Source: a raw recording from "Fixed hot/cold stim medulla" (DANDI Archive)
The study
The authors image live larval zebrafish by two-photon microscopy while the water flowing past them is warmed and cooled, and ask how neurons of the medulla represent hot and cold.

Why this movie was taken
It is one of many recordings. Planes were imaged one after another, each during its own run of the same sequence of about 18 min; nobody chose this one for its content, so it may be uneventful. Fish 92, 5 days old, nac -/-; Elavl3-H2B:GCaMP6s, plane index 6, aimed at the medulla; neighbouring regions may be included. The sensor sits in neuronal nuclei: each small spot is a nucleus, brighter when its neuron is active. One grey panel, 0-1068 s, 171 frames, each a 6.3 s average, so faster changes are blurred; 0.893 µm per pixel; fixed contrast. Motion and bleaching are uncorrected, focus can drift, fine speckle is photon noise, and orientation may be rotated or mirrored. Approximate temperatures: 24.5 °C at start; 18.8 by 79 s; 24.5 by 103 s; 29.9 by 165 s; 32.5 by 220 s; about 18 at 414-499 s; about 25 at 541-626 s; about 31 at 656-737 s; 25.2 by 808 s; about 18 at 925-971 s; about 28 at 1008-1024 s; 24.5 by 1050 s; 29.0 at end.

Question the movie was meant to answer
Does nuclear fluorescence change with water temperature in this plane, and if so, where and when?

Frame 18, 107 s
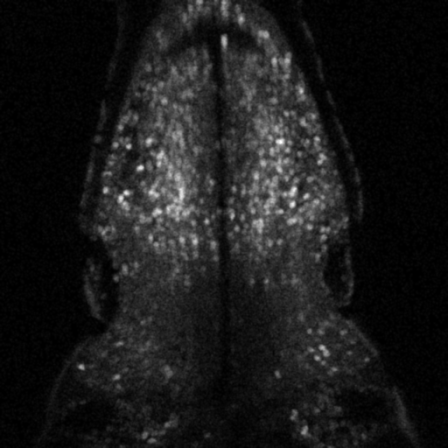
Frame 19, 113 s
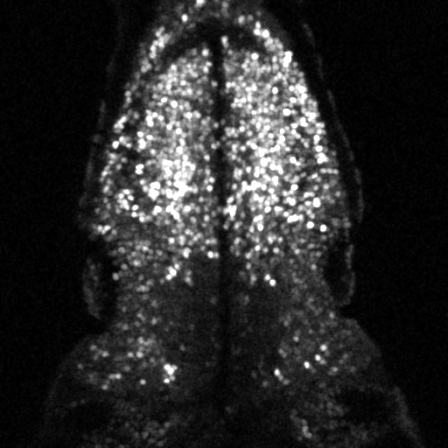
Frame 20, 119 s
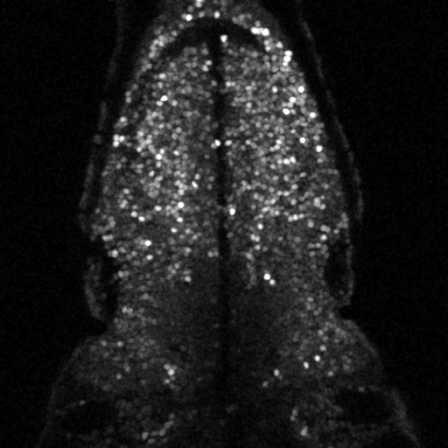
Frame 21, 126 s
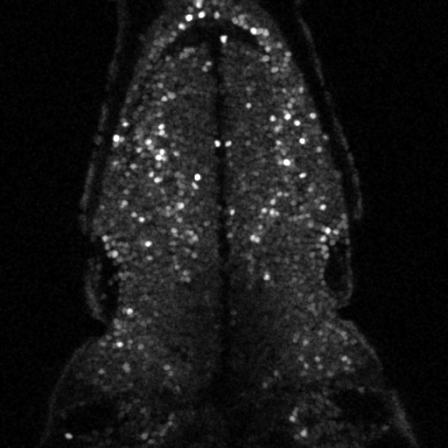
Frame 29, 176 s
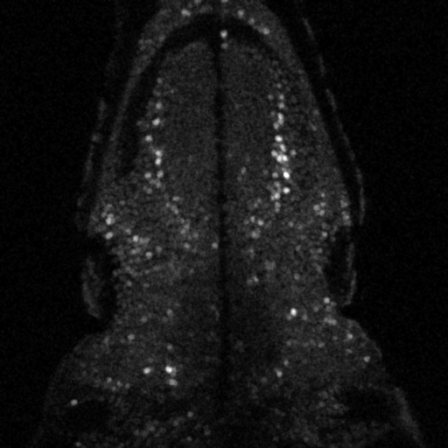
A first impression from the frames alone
A single neuron on one side may mark the start of each rewarming from cold. Seen: a nucleus in closely matching position is intense at 88 s, 515 s and 974-980 s, each just as the water begins to warm from about 18 °C. It does not stand out at 496, 547 or 1005 s, and only a moderately bright nucleus lies nearby in the deep-cold frames. Three recurrences at one phase of three cycles are hard to explain by spontaneous firing. Inference: it could be a rewarming or cold-OFF (rebound) neuron, a type the notes do not describe. At 974 s it is already bright, so onset may slightly precede the warming. A shift in depth repeated at each rewarming could also expose a strongly expressing nucleus. Against that, it is not intense when the water passes similar temperatures while cooling (57, 396, 905 s).

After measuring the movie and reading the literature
Hindbrain neuron fires as deep cold ends
In one larval zebrafish, a single hindbrain nerve cell lit up strongly all three times the water came out of deep cold and stayed nearly dark during the cooling and mild-to-warm warming that could be checked at matched focus, although its third burst began shortly before the recorded temperature rose.

What could not be run comes first: there is no tail or behaviour record, no full-rate data, and no second run of this plane, so the cause of the bursts is untested.

The first reader saw one nucleus near the midline brighten at three rewarmings. It is there. The spot falls on the same pixel in 3 of 3 episodes, beside a separate cold-active neighbour. The trace is nearly flat except for large bursts at 82-101, 509-528 and 955-993 s and one weaker frame at 314 s. Its recurrence score is 7.61; the highest chance score over 1163 candidates and all shifts is 3.18. The windows were chosen knowing this cell, but the margin is wide.

Tissue moves with temperature, so focus was the main worry. Thirty-two frames match the burst frames in surrounding texture and have a median of 5.9 against 179. In averaged blocks, matched focus with near darkness covers parts of two coolings, two warmings from 24-26 °C, the late 18 °C hold and the 25 °C hold, while the next plane matches poorly, 0.55. The middle cooling and the 193-220 s warming are not matched, so the selectivity is shown for two of three events of each kind. The end of each burst coincides with tissue movement, so the apparent shut-off near 24 °C is not secure. Averaging 15 raw frames and display clipping cannot create three separate bursts, but they blur timing by about 6 s and hide amplitude differences.

'Start of rewarming' is only partly right. Half-maximum falls 3 and 10 s after nominal warming in cycles 1 and 2, but 6 s before it in cycle 3, with a rise visible 10-16 s before, while tissue position is flat. Rebound from cold, state or movement could contribute. Decline of the cold-active population alone does not predict it.

As a class the evidence is thinner. Eighteen candidates across six movies pass a loose test; 7 share the cold-range restriction and only 2 start before warming. Three of five other movies exceed every shifted count, all from the same fish; neither other fish does, and only 4 of the 17 other candidates were focus-tested.

The record reports no result and no source paper was found. The nearest paper opened describes fly neurons responding to onset of change in either direction. What remains new is one direction-dependent, cold-exit cell in one larval hindbrain. Randomised warming steps from several cold levels, with tail recording and a volume stack, would decide it.

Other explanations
(a) Focus drift exposing a bright nucleus. For: tissue shifts several pixels at every rewarming, and the ends of bursts coincide with that shift. Against: matched frames before bursts 2 and 3 are dark or only weakly bright, and the nucleus rises in frames 153-156 with tissue position flat. 0.05. (b) Neighbour contamination: resolved separately and silent in burst 2. 0.01. (c) Rebound or adaptation during cold. For: burst 3 starts in the steady 18 °C hold while the average of 100 cold-active nuclei declines from 139 to 105. Against as sole cause: that average had already fallen to about 62 in the earlier hold with no burst. 0.2 alone. (d) Movement or arousal. For: no tail record, and an early third onset suits it. My earlier evidence against it, silence at 113 and 597 s, is withdrawn because those frames are not focus-matched. Registration quality at frames 153-157 is normal (0.77-0.80), so there is no gross movement at the third onset. 0.2. (e) Chance: 7.61 against 3.18. Below 0.01. (f) Error in the temperature times in cycle 3. Against: tissue displacement begins only at about 974-980 s. 0.1. (g) Absolute-temperature tuning: contradicted in focus-matched cooling 1 (21.4-19.5 °C, F max 17). 0.02.

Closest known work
Nearest that I opened: PMC10624821 (passages only), Drosophila central thermosensory neurons firing at the onset of temperature change, with ON/OFF responders described as a known class. Same: transient, change-driven central thermal response. Differs: those fire for heating and cooling alike and independently of baseline; this cell is one-directional and active only on leaving cold. Left as new: the rewarming-from-cold case in a vertebrate hindbrain, one cell of one fish. PMC9946826 (passages only), mouse cortical cool and warm cells, transient or sustained; no rewarming-from-cold cell in the passages read. PMC6584069 (abstract only), auditory offset bursts by post-inhibitory rebound: a mechanism analogue. PMC8374708 (keyword search, no match) and PMC11332243 (keyword search) gave nothing closer. Zebrafish whole-brain heat studies from the Haesemeyer laboratory are a lead from memory, not retrieved or read, and could contain such cells.

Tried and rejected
Rejected: neighbour contamination, chance, simple focus drift, absolute-temperature tuning. Claims dropped or narrowed: uniqueness of the broad phase; lateralisation (no mirrored match in this plane, a check, but depth could hide it); amplitude comparison (saturation); silence at 113 s and 597 s as evidence against movement (unmatched focus); the off temperature (texture changes there). Went against me: plane 7's best score, 2.05, is below its null maximum 3.73, and fish 95's 2.01 below 2.46; fish 72 has no hits; plane 7's excess vanishes at thresholds of 2 or more; the scoring windows were chosen after seeing this cell. The first registration script failed on a library argument and was rewritten.

